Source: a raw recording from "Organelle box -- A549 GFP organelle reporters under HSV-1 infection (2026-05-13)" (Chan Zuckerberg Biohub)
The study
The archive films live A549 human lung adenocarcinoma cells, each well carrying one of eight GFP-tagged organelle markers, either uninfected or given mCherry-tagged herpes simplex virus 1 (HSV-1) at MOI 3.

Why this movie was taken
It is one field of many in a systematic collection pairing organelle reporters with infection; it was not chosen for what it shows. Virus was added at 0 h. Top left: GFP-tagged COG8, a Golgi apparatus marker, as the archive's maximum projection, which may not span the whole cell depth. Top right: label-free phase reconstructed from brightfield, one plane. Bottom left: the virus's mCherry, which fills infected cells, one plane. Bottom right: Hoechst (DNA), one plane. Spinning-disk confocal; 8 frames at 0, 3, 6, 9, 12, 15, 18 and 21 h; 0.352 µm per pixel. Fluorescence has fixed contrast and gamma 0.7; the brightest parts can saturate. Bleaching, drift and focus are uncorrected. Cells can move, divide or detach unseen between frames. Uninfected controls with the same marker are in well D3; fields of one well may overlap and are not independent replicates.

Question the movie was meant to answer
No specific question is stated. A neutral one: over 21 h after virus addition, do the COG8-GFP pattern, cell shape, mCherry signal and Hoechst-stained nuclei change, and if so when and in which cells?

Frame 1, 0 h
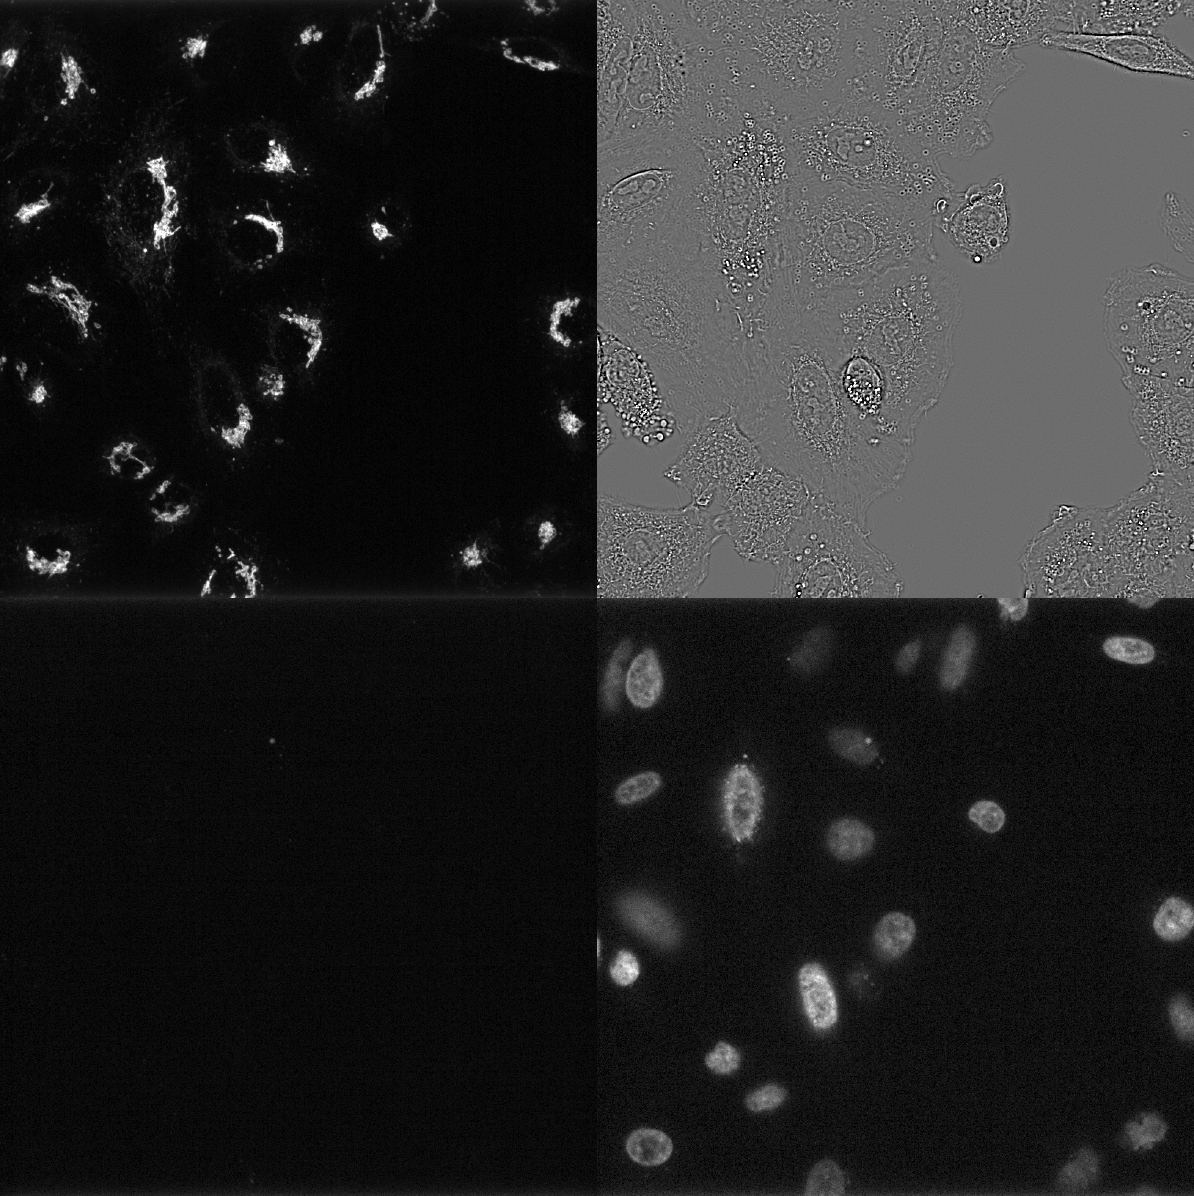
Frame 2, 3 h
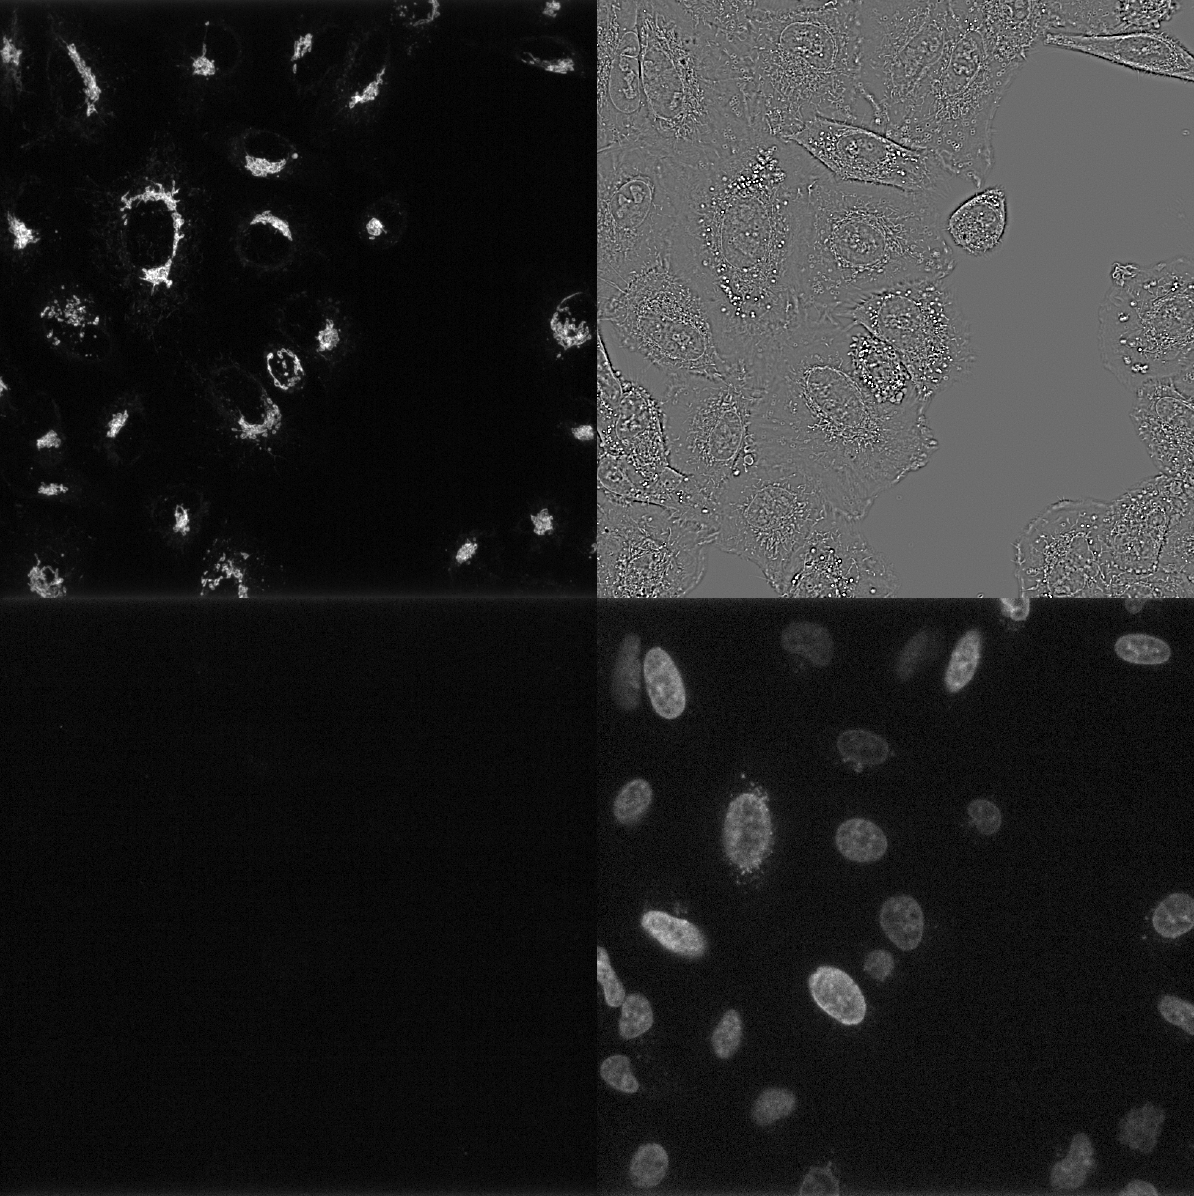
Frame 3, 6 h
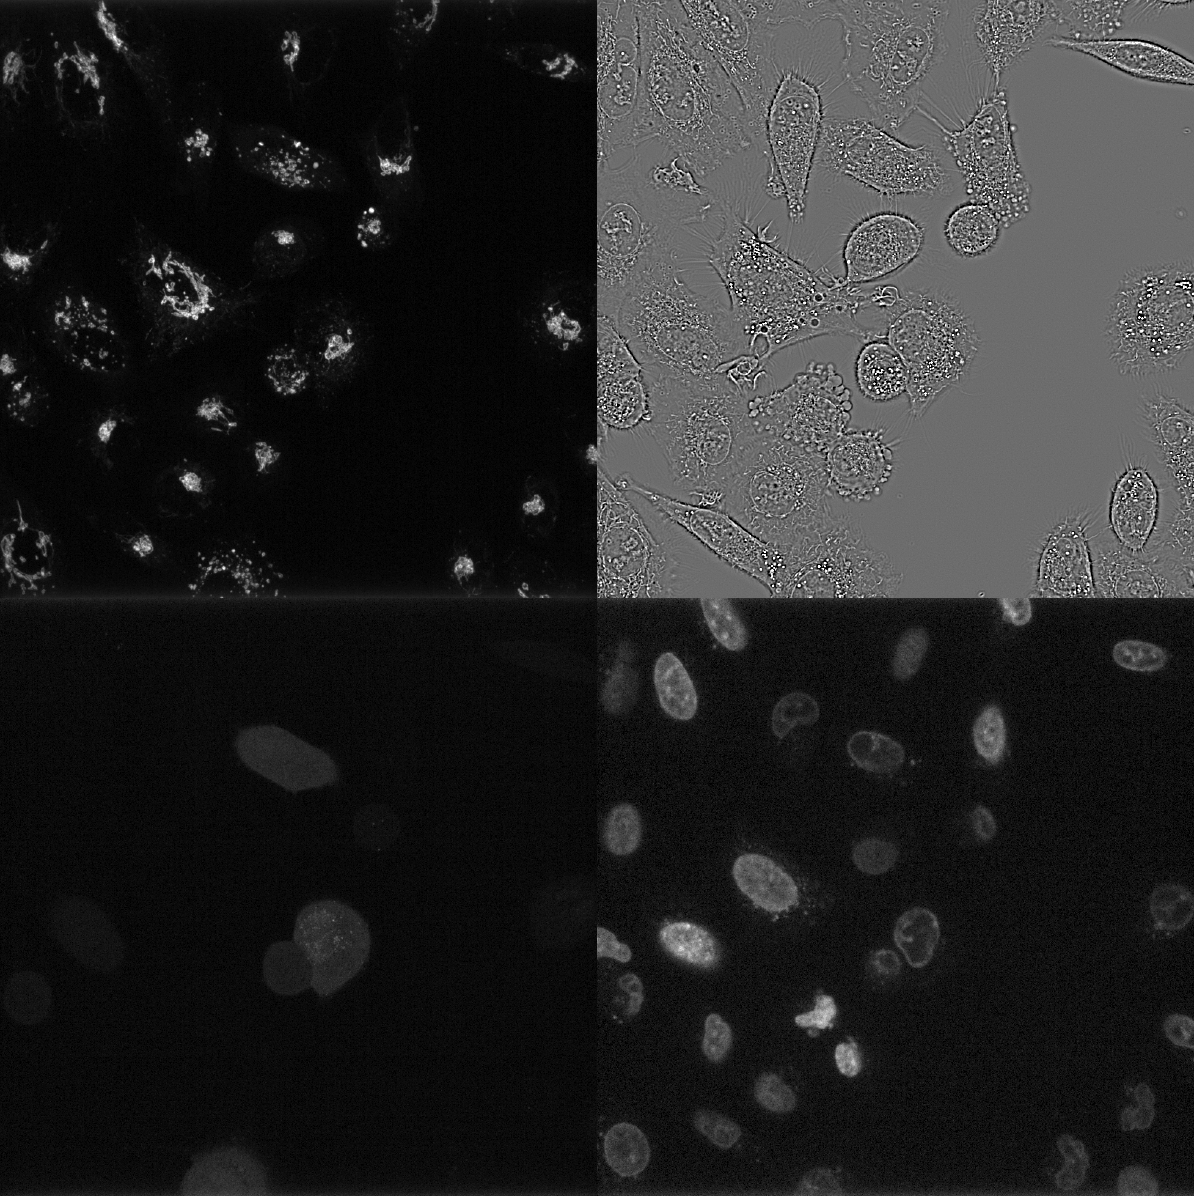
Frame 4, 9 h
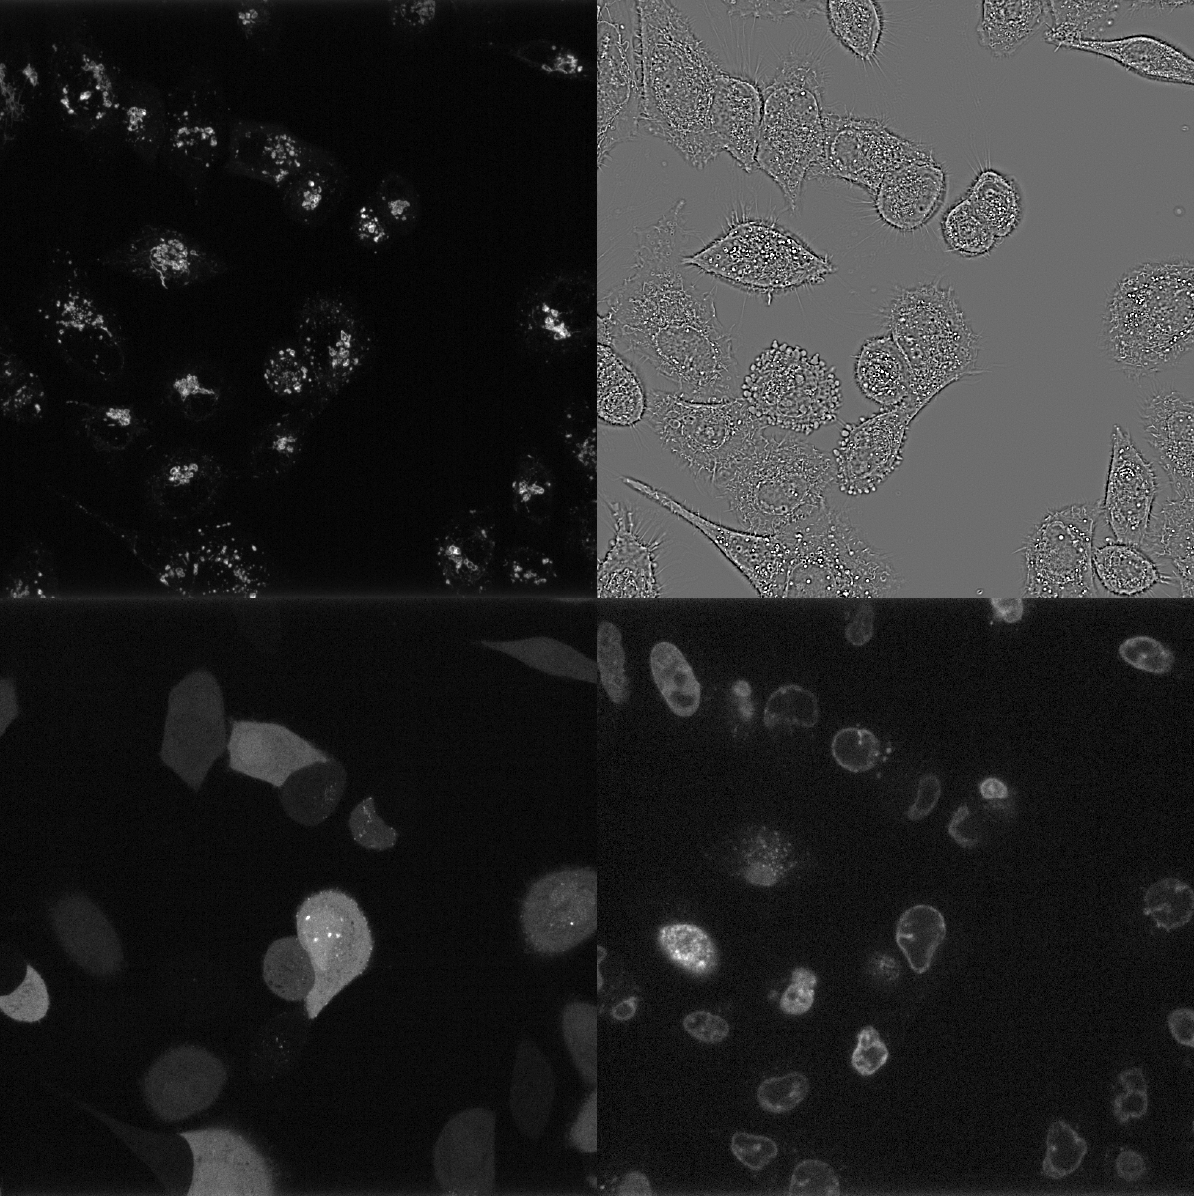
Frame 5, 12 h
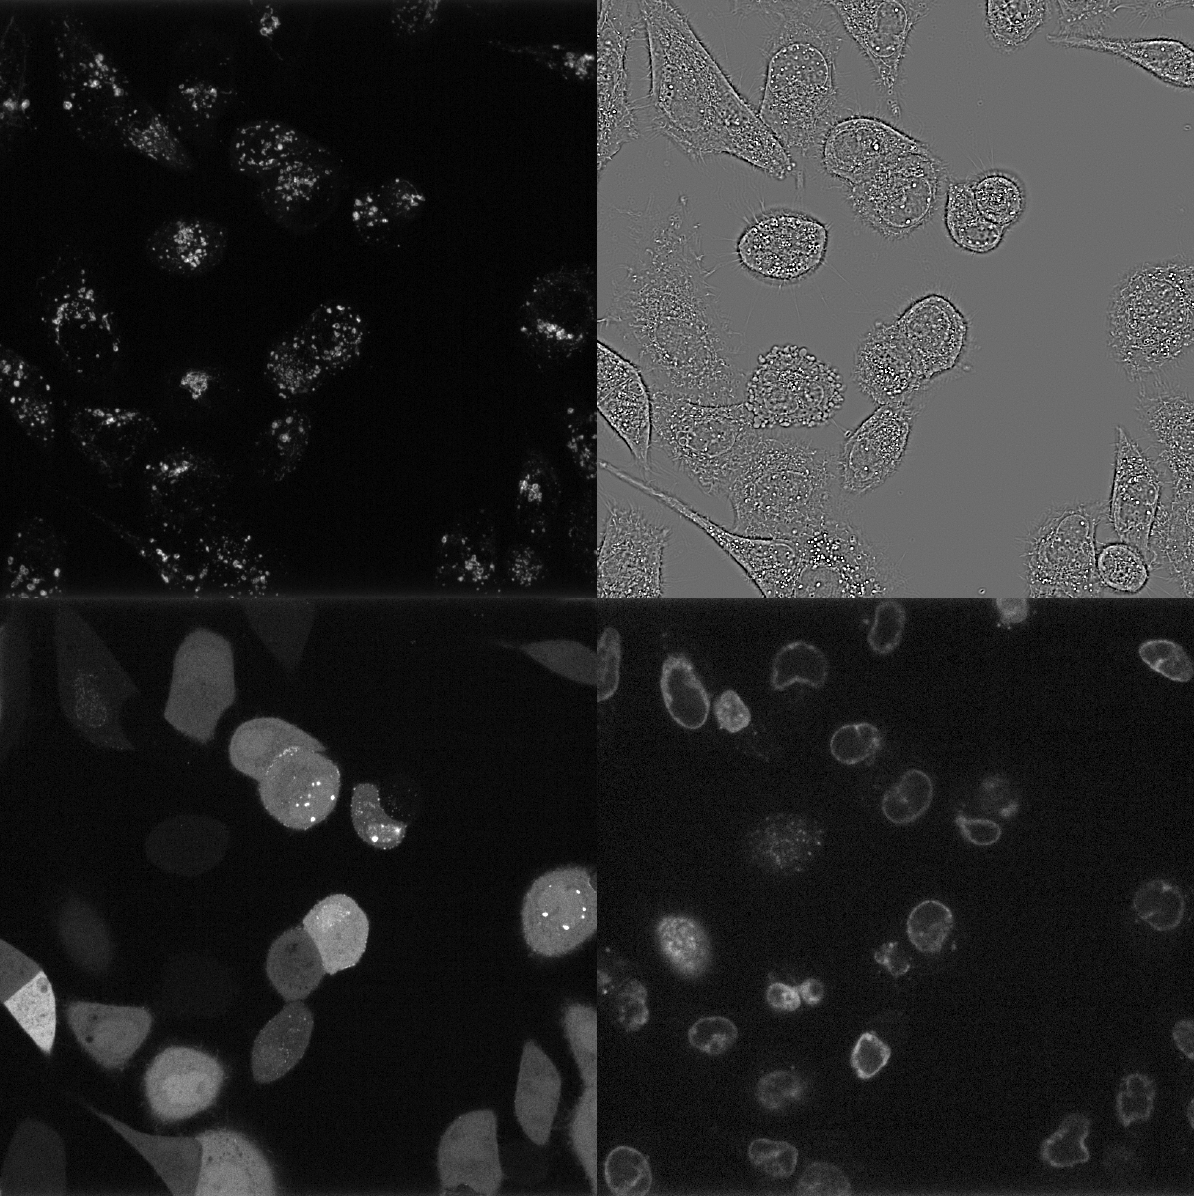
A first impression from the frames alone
Golgi dispersal appears before detectable mCherry in several cells. Frames: COG8 is already fragmented at 3 h in two cells that become mCherry-positive at 6 h. At 12 h it is fragmented in one barely positive and one mCherry-dark cell that later glow. Known: Golgi fragmentation is usually linked to late HSV-1 events. Inference: either the reporter lags far behind infection, or an early viral or paracrine effect acts on the Golgi. Some early cases could be cell-cycle remodelling.

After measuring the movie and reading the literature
Golgi seldom breaks before viral red glow
In one of four fields of herpes-infected lung cells, a few cells (two of them clear) broke up their Golgi one 3-hour frame before the virus's red reporter was detectable, but most cells turned red first or in the same frame and the other three fields showed no reliable excess.

The test that would settle this, staging each cell by immediate-early and late viral proteins, cannot be run on these movies, and the lead does not replicate outside the main field. Pre-onset fragmentation there is 8 of 76 tracks against 7.0% in time-matched controls (p=0.16).

What is seen is narrower than the first reader's title. HSV-1 infection scatters the Golgi in this well: median COG8 piece number reaches 6.45 in red cells at 21 h, against 1.00 in controls. In the main field two interior cells were convincingly scattered while dark. The left cell is a ribbon at 0 h, punctate at 3 h with no mCherry, and faintly red at 6 h. The upper-left cell is scattered and dark at 9 h and red at 12 h. The bottom-edge cell is cut by the frame and was loose at 0 h. Of the two 12 h cells as I located them, one was already red and the other was probably dying.

The usual order is the reverse or unresolved. Of 109 tracks the Golgi broke first in 19, in the same frame in 35, later in 46, and never in 9. Some of the 19 are intact ribbons, edge cells or assignment errors. At 3 h infected-well cells are no more fragmented than controls (6/124 against 4/50).

The cause is untested. I favour reporter lag with 3 h sampling. Chromatin margination, which accompanies replication-compartment growth (PMC6832731), rises in the dark frame before onset: 29% of cells exceed the control 90th percentile, against 7% one frame earlier. So infection can run ahead of visible mCherry. But this does not attach to the cells that matter: only 2 of 16 early-fragmented cells show it, the main field shows no rise (3/20 to 4/24), and rim ratio does not predict early breakup. An early viral effect therefore stays open. A paracrine effect is unlikely, since almost all cells turn red and no early excess exists. Mitosis scatters COG8 in controls, though the two clear cells show interphase nuclei in the frames seen.

Single-plane mCherry beside a projected GFP channel could hide faint virus signal and manufacture part of the lead; raising the mCherry cut-off indeed enlarges it (13 to 22%).

The nearest opened paper, PMC7948757, places Golgi fragmentation late, after gC. Nothing here contradicts it, because the promoter of this mCherry is not stated. What is left is two cells in one field, one of which, weakly red and never marginated, partly re-gathered its Golgi. That is a lead, not a finding.

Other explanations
1. Early viral effect on the Golgi before late genes: about 15%. For: left cell broken at 3 h with ordinary chromatin. Against: no excess at 3 h in four fields (6/124 against 4/50). Untested without a staged virus or polymerase block.
2. Measurement or chance: about 10% as the full account; certainly explains part of the 19 'Golgi first' tracks (stretched ribbons, edge cells, wrong territory, a dying cell). Outside the main field it is sufficient (8/76 against 7.0%). It does not explain the left and upper-left cells.
3. Mitosis or other cell-cycle change: about 7%. Metaphase cells in D3 have scattered COG8. Both convincing cells have one interphase nucleus in the frames seen; unseen events within 3 h are not excluded.
4. Paracrine effect on uninfected cells: about 3%. Against: no excess at 3 h or two frames before onset, and almost every segmented cell turns positive (2 dark of 133 at 15 h, 0 of 128 at 21 h). No conditioned-medium or UV-virus control exists.

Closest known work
Nearest: PMC7948757 (opened, passages), eYFP-ICP0/gC-mCherry HSV-1 in fibroblasts: Golgi compacts through stages 1-3 and fragments at stage 4, late, with loss of the MTOC. Same: single-cell staging of Golgi breakup. Differs: staged proteins; here one mCherry of unstated kinetics, COG8, A549, live tracks. Left as new: only that two cells broke before this particular reporter was detectable.
Others:
- PMC9262197 (opened, passages): same virus in U2OS, fixed at 6 hpi; GM130 clustered early, dispersed late.
- PMC5572415 (opened, passages): neurons; over 60% of ICP8-positive cells fragmented at 8 hpi, only in ICP8-positive cells; Src/Dyn2 phosphorylation raised at 4 hpi. Cites Campadelli 1993 (Vero, HEp-2; not opened).
- PMC2882321 (opened, passages): ICP0 dismantles microtubules from the early phase; a possible early route.
- PMC5671993 (opened, passages): mCherry HSV-1 onset differs by over 3 h between cells at MOI 5; no Golgi.
- PMC6832731 (opened, passages): chromatin margination accompanies replication-compartment growth.
- PMC6570482 (opened, passages): abortive and low-expressing cells; relevant to the left cell, no Golgi.

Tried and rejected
- Excess at 3 h: none.
- Replication outside the main field: none at eff>3, >4 or >6.
- Rim ratio as predictor of early Golgi breakup: none.
- Hidden mCherry in the left cell at 3 h: none in nuclear, 25-pixel or 40-pixel disks. Upper-left cell at 9 h: disk 3.53, just above random-site median 3.36, which includes glow from red cells.
- My earlier estimate that one cell in ten truly leads is withdrawn.
- Projection, averaging, excerpting: the GFP projection can overlay neighbours or omit depth, and mCherry is one plane, so faint out-of-plane mCherry could be missed and create a lead. Nearest-nucleus assignment did create false cases. Gamma was inverted before measurement; no frames are averaged; no splice was noticed. Persistent puncta over several frames in the two convincing cells make focus an unlikely cause.
- Tests needed but impossible here: direct immediate-early and late protein staging, polymerase inhibitor, UV-inactivated virus, shorter intervals, a second well, blinded scoring.

